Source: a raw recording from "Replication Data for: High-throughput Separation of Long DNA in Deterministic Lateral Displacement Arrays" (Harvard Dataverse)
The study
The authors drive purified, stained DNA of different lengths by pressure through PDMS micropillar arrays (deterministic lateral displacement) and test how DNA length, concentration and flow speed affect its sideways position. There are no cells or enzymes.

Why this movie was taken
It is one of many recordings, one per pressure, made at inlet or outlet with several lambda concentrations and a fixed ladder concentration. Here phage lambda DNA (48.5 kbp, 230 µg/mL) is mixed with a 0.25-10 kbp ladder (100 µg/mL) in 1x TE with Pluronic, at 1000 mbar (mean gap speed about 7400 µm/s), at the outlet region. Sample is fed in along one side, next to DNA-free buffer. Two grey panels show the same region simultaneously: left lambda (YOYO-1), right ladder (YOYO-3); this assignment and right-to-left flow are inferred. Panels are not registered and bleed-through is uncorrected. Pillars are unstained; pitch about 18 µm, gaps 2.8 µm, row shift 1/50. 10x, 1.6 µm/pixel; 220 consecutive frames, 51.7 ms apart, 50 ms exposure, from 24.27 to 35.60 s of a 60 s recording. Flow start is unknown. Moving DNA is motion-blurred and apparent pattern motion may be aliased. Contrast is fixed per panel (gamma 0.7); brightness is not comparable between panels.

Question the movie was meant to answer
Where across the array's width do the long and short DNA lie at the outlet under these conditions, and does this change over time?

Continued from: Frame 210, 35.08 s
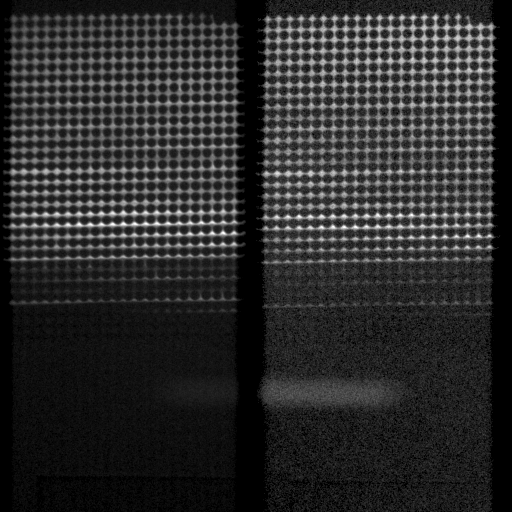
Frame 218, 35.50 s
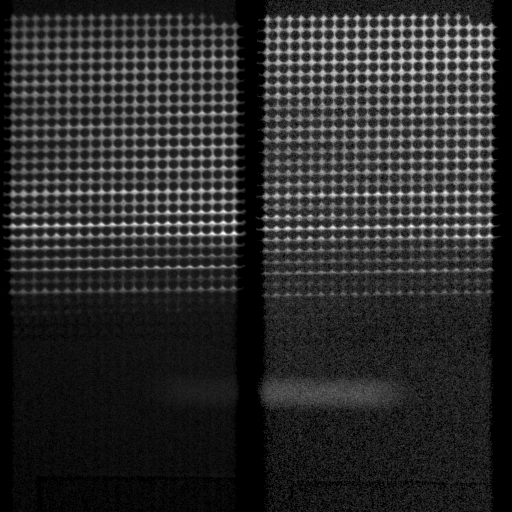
Lambda's load sweeps from deep lanes back to the buffer-side band, repeating the ordered sequence of 28.87-28.98 s. Several deep lanes brighten upstream at 35.24 s. The upstream loading then appears about two rows nearer the buffer at 35.29 s and roughly three rows nearer again at 35.34 s, while the first lanes fade. By 35.44 s the deep load has gone and adjacent band lanes carry most lambda. About 1 mm/s sideways far exceeds diffusion, so a dense patch with a slanted front probably reached successive lanes in turn, fitting viscoelastic waves; its recurrence makes chance less likely.

The separate outer stream persists to 35.34 s, lasting about half a second and so, at 3-5 mm/s, probably 1.5-2.5 mm long. The row beyond it carries weaker pulses throughout, until 35.44 s. The stream's inner neighbour fills upstream at 35.34 s and replaces it by 35.44 s, and the row beyond is nearly empty by 35.50 s, so the fringe retreats about two rows. The band's outer lanes also weaken, but its brightest lanes barely shift.

Ladder mirrors the band and stays strong toward the far wall. Over eleven seconds, separation has remained partial, fluctuating without lasting drift.

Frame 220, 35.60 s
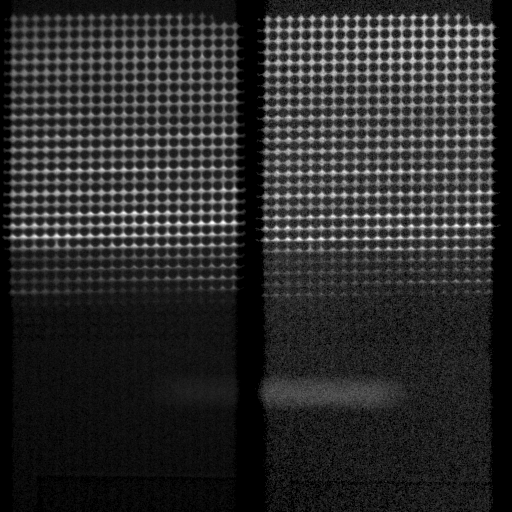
Lambda's dense band widens on both sides as one patch replaces another. At 35.55 s four adjacent lanes near the buffer are loaded, mainly upstream. By 35.60 s the third carries its excess mainly downstream, while the fourth, one row nearer the buffer, is bright over its upstream two-thirds. A lane about four rows inside the band's middle also fills from upstream, so lambda is probably arriving in several separately routed patches rather than spreading sideways here.

The fringe changes independently. The bright stream three rows outside the band at 35.50 s weakens from upstream and is faint by 35.60 s, as its outer neighbour loads upstream. The outermost visible lane dims without moving.

The ladder panel repeats these lanes and stays strong toward the far wall. The movie therefore ends with long DNA concentrated near the buffer side and short DNA abundant farther in: partial separation, unsteady over tenths of a second but without lasting drift. Shared transport and bleed-through still limit how precisely ladder can be placed.

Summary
This cell-free device sorts DNA coils by size: small coils zigzag with the flow between pillars, while coils above a critical size are bumped along tilted rows. Here lambda is soft, fast-moving and at about twice its overlap concentration [PMC10893274], so its coils probably stretch, overlap and move collectively. Throughout 24.27-35.60 s, most lambda left in a band inside the DNA-buffer edge, with weaker lambda reaching the far wall. Its load came in patches that ran right to left at about 3.5 mm/s and changed lanes within tenths of a second. Lambda spread into deeper lanes at 27.63 and 28.82 s, then regrouped by 28.67 and 29.08 s. At 30.84 s the load moved inward while the fringe briefly reached outward. A bright clump crossed at 33.22-33.32 s at about 5 mm/s. Repeatedly, deep lanes loaded first and lanes nearer the buffer just afterwards. Diffusion is far too slow for these changes, so routing upstream, perhaps by viscoelastic waves, is more likely.

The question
Partly answered. Lambda is most concentrated about 55-68% of the way across the roughly 30-row array, measured from the far wall, where it is two to four times denser than beside that wall. A fringe reaches about 85-90%, leaving only three or so free rows. Ladder signal is strong at the far wall, dips by about a fifth, then rises again in lambda's lanes; the ladder-to-lambda ratio falls about threefold from far wall to fringe and hardly changes in time. Separation is therefore partial. The ladder excess that does not follow lambda lies within about eight rows of the far wall, about as far as ladder reached in a recording with sixty-fold less lambda at twice the pressure. Beyond that, the ladder panel follows lambda almost exactly, as ladder carried along, exchanged dye and bleed-through would all do. The clump suggests that bleed-through supplies at most about a quarter to a third of it. The outer edge fluctuates by two or three rows, but neither band nor edge drifted measurably over 11 s. Without the matching inlet view, the sideways displacement of either DNA cannot be measured.

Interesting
1. Load appears in successive lanes toward the buffer (27.58-27.73, 28.87-28.98, 29.13-29.29, 33.79-33.99, 35.24-35.34 s) at roughly 0.7-1 mm/s. Across the movie this order in the deep lanes exceeds chance, although one sequence (32.03-32.13 s) ran the other way. It could be a dense patch with a slanted front, formed by crowded lambda. Confidence is fairly good for the order, moderate for the cause. Test with millisecond exposures, upstream imaging and diluted lambda at the same flow speed; monitor inlet pressure to exclude pulsing.

2. Main band and fringe vary independently in load (for example 30.27-30.84, 35.50-35.60 s); their loads show no correlation over the movie, though their positions share a weak tendency. The fringe may carry more strongly bumped tangles or larger coils rather than the band's tail. The cause is uncertain. Test by imaging single molecules, using sparse labelled lambda among unlabelled lambda, and by collecting the fringe for sizing.

3. The bright clump's ladder-to-lambda ratio is about a quarter of that in the lanes (33.22-33.32 s). It may be mainly lambda, with real ladder in the lanes. Clipping cannot explain the difference, but dye exchange could, so confidence is moderate. Test with lambda-only and ladder-only controls and swapped dyes.

